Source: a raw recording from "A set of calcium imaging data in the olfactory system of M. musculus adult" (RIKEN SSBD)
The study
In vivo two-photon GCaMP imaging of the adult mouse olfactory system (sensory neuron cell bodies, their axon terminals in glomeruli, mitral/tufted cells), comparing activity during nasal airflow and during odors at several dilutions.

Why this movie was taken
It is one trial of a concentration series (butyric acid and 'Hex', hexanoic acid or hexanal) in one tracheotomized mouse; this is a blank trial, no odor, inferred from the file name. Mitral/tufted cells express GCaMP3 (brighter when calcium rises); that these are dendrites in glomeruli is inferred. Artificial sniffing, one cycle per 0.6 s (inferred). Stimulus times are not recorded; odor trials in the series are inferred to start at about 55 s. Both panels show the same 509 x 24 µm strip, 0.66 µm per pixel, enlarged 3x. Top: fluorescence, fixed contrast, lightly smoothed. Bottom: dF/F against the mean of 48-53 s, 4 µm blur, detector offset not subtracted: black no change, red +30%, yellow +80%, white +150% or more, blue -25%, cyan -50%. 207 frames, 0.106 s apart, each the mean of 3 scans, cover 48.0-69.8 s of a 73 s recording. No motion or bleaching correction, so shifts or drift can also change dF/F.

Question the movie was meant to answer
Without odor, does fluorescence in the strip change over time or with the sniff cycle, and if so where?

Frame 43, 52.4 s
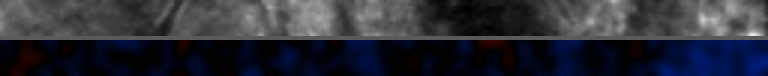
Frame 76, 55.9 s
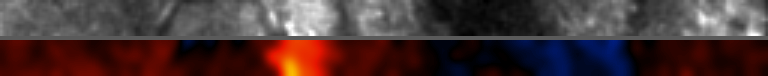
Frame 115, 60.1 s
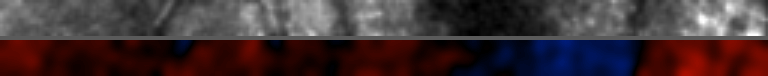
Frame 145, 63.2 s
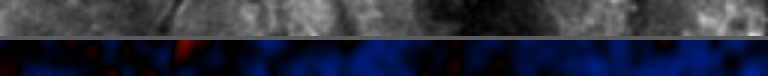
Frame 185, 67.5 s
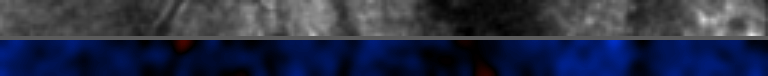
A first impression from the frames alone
Suppression deepens sniff by sniff in one glomerulus, stops at a sharp border, and is released within one or two sniffs. The tuft's output neurons fall progressively from 55.4 s to about 30% low at 60.9 s, while the neighbour across a border a few micrometres wide shows an enlarged positive ripple. The suppression shows no adaptation, unlike the excitation in the bright tuft, which has nearly gone by 60 s. It therefore does not simply follow that tuft's output. Recovery to average at 61.3 s is fast, although the trough at 61.7 s is still low. Periglomerular or short-axon inhibition, or loss of tonic sensory input, could do this. The first predicts unchanged sensory axon calcium, the second a fall in it.

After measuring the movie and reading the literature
A glomerulus is quieted during a blank trial
In the one trial labelled as having no odor, one cluster of smell-relay dendrites dimmed over about ten sniffs, lost about half of its sniff-by-sniff calcium ripple, and recovered within about two sniffs at the time odor responses end in the same mouse's odor trials, so the blank probably carried some timed stimulus, possibly a trace of odor.

What cannot be tested comes first: there is one blank trial, no olfactometer trace and no sensory-axon signal, so neither the cause nor the mechanism is shown. A spatial-pattern test for trace odor was equivocal.

The mitral/tufted dendrites imaged here brighten a little with each artificial sniff before any stimulus. In the blank, the tuft right of the dark gap then dims. Its sniff-averaged fluorescence falls, unevenly, to 24% below baseline at 60.7 s, against a baseline scatter of 4%, and is back by 61.9 s. The loss ends at the dark gap before the brightest end, over about 14 µm, while beyond it mean and ripple rise. Local image shift is small and texture is kept (0.97). The observation is real, with corrections: '30%' is the trough, the fall is not monotonic, and the depth depends on an unknown black level.

The dimming also removes rhythm. The tuft's ripple falls to 0.47 of baseline while its mean falls to 0.80. This is unchanged by offset, present in 6 of 6 sub-areas, and visible in the separately computed lower panel. Proportional dimming would not do this. The same happens in 3 of 3 odor trials that suppress this tuft.

The other movies change the meaning. The same tuft shows sustained suppression in 3 of 4 odor trials; the fourth, stronger butyric acid, excites it after a brief dip. Odor responses run from about 55.0 to 61.7 s, and the blank's suppression from 55.7 to 61.4 s. Four other tufts in the blank step up at 55.1-55.6 s. I therefore favour a stimulus-locked cue, possibly trace odor. Against trace odor, the left tuft, which every odor drives by about 350%, rises only 8%, and the odor suppressions begin as steps whereas the blank deepens over sniffs, clearly in 1 of 5 movies.

The first reader's point that suppression does not follow the bright tuft holds within the strip: no tuft correlates significantly with it. Its driver may lie outside. I infer that suppression cancels part of the ongoing airflow-driven activity. Published dual-color imaging favours reduced drive, since suppressed calcium nearly always came with suppressed glutamate; a model of decreasing-then-increasing glomeruli favours periglomerular inhibition.

Suppression, multi-sniff change and reversal with concentration are known in kind. What I did not find in print is slow, nearly full suppression in a nominal blank. With one tuft in one blank, and the presumed source paper (Iwata et al. 2017, cited) not openable, this is chiefly a warning that the blank may not be stimulus-free.

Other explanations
1) Less sensory drive (receptor-level inhibition or less transmitter release): about 45%. For: ripple falls with the mean; in print, suppressive mitral/tufted calcium was nearly always matched by suppressed glutamate (PMC8059884). Untested here: no axon or glutamate signal.
2) Periglomerular/short-axon inhibition: about 35%. For: suppression at 1:8100 and excitation at 1:900 butyric acid match the decreasing-then-increasing class, which that paper's model ascribes to periglomerular inhibition (PMC11908152). Against: depth does not scale with activity in the strip, and sniff-mean correlation with other tufts in the blank is not significant (r -0.17 to 0.51, n=11); drivers may lie outside the strip.
3) Spontaneous or state change unrelated to a stimulus: about 15%. Against: both edges lie at the odor window. For: only one blank, so coincidence cannot be measured.
4) Movement, focus, absorption or bleaching: about 3%. Against: a check, and ripple loss beyond proportional dimming.
5) Mislabelled trial: low; responses are far weaker than at any dilution opened.
(Rivals 1 and 2 are mechanisms within the stimulus-locked account or rival 3; they do not sum with it.)

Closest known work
Nearest opened: PMC11908152 (passages read): mitral/tufted glomeruli suppressed at low and excited at high odor concentration (92 in their data), as this tuft is for butyric acid. Left as new: slow suppression in a nominal blank, with the ripple halved, in one tuft and one trial.
PMC8059884 (passages read): facilitating, adapting and suppressive responses over successive sniffs; suppression of calcium nearly always with suppression of glutamate. Real odors, not blanks.
PMC13116878 (passages read): basal glomerular activity partly airflow-driven, permitting graded decreases.
PMC7335155 (passages read): antagonism between odors and some inhibitory responses at sensory axons.
Iwata 2017 and Inagaki 2020: seen only as citations. PMC7443284 could not be opened.

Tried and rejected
Motion, focus and bleaching as causes. Suppression as a mirror of another tuft (no significant sniff-by-sniff correlation, n=11). The mean-ripple correlation (r 0.85-0.95) as evidence by itself: baseline sniffs already give 0.69-0.86. Spatial pattern as proof of trace odor: equivocal, null window reaches |r| 0.78. A wider claim that any tuft low in fluorescence loses ripple: lows also seen in other tufts had ratios 0.09-0.74 (5 of 5 below the fluorescence ratio), but these tufts were picked for low mean, two or three follow odor offset, and I do not claim it. An exact percentage depth: not obtainable without the black level.

